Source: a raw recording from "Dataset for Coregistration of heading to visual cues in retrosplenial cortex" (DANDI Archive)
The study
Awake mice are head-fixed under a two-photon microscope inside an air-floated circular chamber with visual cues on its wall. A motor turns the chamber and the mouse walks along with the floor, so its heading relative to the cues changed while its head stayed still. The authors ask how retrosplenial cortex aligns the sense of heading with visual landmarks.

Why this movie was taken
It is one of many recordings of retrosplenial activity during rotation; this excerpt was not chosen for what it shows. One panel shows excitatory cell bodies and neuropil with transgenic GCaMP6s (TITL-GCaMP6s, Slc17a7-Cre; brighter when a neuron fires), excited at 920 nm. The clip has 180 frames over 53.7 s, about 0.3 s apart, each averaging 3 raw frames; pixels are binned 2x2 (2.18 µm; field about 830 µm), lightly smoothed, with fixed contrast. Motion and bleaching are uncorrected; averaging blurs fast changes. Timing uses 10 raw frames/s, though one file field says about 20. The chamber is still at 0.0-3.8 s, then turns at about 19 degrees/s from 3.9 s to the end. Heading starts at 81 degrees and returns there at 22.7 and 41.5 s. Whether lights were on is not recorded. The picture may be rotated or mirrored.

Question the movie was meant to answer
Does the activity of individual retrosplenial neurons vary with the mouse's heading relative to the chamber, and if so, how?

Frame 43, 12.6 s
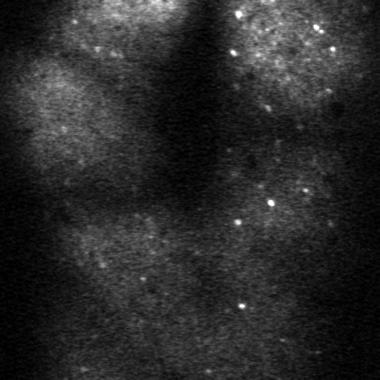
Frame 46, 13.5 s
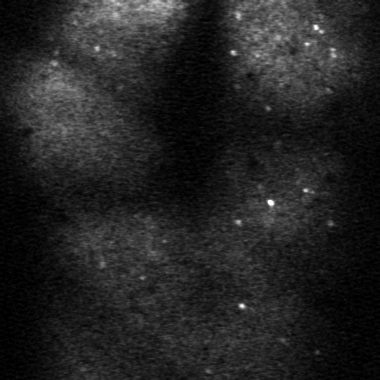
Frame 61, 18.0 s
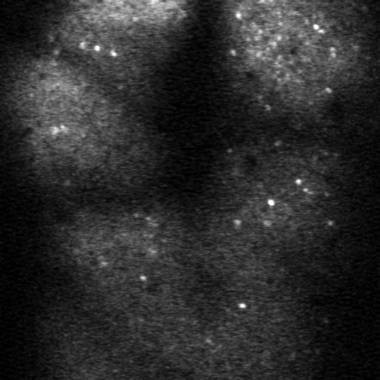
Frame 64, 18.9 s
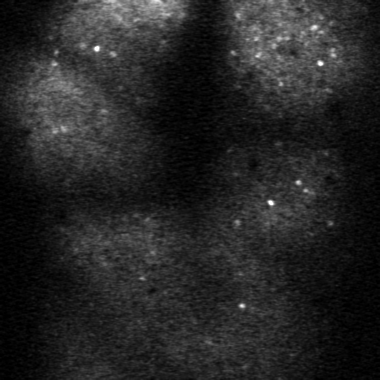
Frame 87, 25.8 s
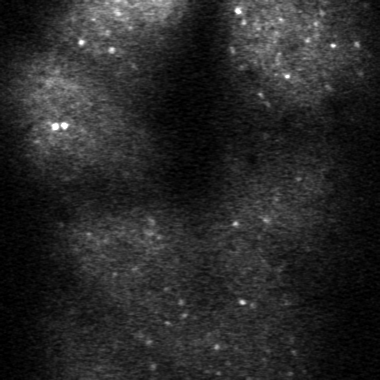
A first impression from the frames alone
An ordered build-up precedes brain shifts: outer cells first, border cells last. Seen: the elongated cell between the patches and outer upper-right cells are visible before the border cells in several cycles. Examples are 7.5-10.5 s before border cells at 12.0 s, 21.3 s before 24.3 s, 41.4 s before 42.6 s, and 50.4-51.9 s before 53.4 s. The border group is usually on about 1-2 s before a large displacement (25.5, 33.0 and 43.2 s). Inference: activity may build toward self-initiated movement or an arousal change rather than follow it, which differs from the summary's emphasis on time since movement. A slow depth drift through slightly tilted tissue would also light cells in a spatial order, so this is a candidate only.

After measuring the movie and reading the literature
Cells seem to light before brain shifts
A few hand-picked brain cells often brighten in a loose order before the brain picture jumps, but the tissue is already sliding and stretching by then, so they may be drifting into focus instead of announcing a movement, and this clip cannot settle which.

First, what failed. If drift through focus fully explained the cells, a motion model fitted before jumps should work at other times; it does not, for any of three cell groups. Depth cannot be measured here: there is no z-stack, inert marker or walking record. The account below is therefore the likeliest one, not a demonstrated one.

The first reader saw right-side retrosplenial cells light in order before the brain picture jumped: outer cells and an elongated cell first, midline-border cells last. For five traced cells this is clear in 3 of 7 approaches, marginal in 1, tied or partial in 2 and absent in 1. Elongated and outer cells are brighter than chance before jumps; border cells are not securely so (p=0.087). Across 209 cells there is no excess of pre-jump brightening, no repeatable order and no relation to position, and other outer cells break the rule.

What precedes 6 of 6 jumps is a slow slide of the tissue in one direction, steeper than any shift control. Left and right patches meanwhile move oppositely, so the tissue deforms (r=-0.93), and this survives when only dim pixels are tracked (r=-0.83). Dim texture also changes with the drift at held-out times, although texture changes from different ramps barely match each other. Over the whole clip, motion predicts 90 of 209 cells beyond their own controls, against 14 expected, including the named groups with about a fifth of their variance; but time since the last jump also predicts 90, and time to the next jump 52. Adding time to jump to motion gives no gain for the named cells. Cells keep pace with the drift or lag it by up to 1.5 s.

Slow drift bringing cells into focus is my best explanation, at about 50%. Real activity accompanying a postural or arousal change that also moves the brain is next, at about 25%. Activity that anticipates movement is not supported.

The raw data handling could contribute. A single optical plane cannot separate depth from firing; averaging three frames blurs onsets to 0.3 s; no motion was corrected in the clip, and sub-pixel alignment can alter texture; the 54 s excerpt holds only six jumps. A second clip of the same field has a repeatable pre-jump pattern but no outer-first gradient, and its drift is not beyond controls.

The source paper corrected X-Y motion only and, in the passages read, does not report this. The nearest opened paper, Ryan et al. (PMC7318612), already shows depth shifts imitating behaviour-linked signals.

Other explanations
1) Real activity that accompanies or follows a slow postural or arousal change which also drifts the brain: about 25%. For: time since jump predicts 90 of 209 cells, border lags drift by 1.5 s, and the pre-jump motion model does not transfer to other times. It cannot be excluded without an inert marker.
2) Selection of a few salient, slowly varying cells from 209 with six events: about 15% as the sole cause. For: no population ramp or position rule. Against: outer and E exceed all shift controls before jumps, although the cells were picked for that.
3) Genuine anticipatory build-up toward self-initiated movement: about 8%. For: E and outer raised before jumps; time to jump alone predicts 52 of 209 cells above their own null, less than motion or time since jump, and E with R2 0.11. Against: no reproducible ramp, and adding time to jump to motion does not raise R2.
4) Heading tuning plus coincidental jumps: about 2%. Heading fails on held-out blocks (R2 -0.43 to -0.60), though 2.6 turns is little data.

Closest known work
Nearest: PMC7318612 (Ryan 2020; opened). Same: axial shifts of microns in a behaving mouse make structures at different depths brighten or dim and mimic behaviour-linked activity. Differs: synaptic boutons in V1, depth measured with a vessel dye, tied to running. Left as new here: at most slow drift before jumps coinciding with cell-by-cell onset in retrosplenial cortex, with depth unmeasured.
PMC5557927 (Mao 2017; opened). Same area and repeatable sequences; differs: tied to track position during movement, not to brain shifts.
PMC12119086 (haemodynamic occlusion in GFP two-photon imaging; not opened, abstract only).
PMC10082791: source paper (opened), X-Y registration only.
A search for brain motion coupled to the abdomen, recalled as a lead, returned nothing relevant.

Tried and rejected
Population pre-jump enrichment and split-half order: not above chance in the main movie. Position rule: null. Transfer of the pre-jump motion model to other times: failed. Pre-jump drift in 16005540: not beyond shift controls. One-frame drops as proof of plane change: few (0.31 per moving frame, 0.01 otherwise), and rises at jumps may be real calcium bursts. Displacement nearest-neighbour prediction exceeds every shift control in the main movie and 16005540 only, not in the other four. Matching named cells into 16005540: failed. Time-to-jump scores in jump-free movies are degenerate and ignored.

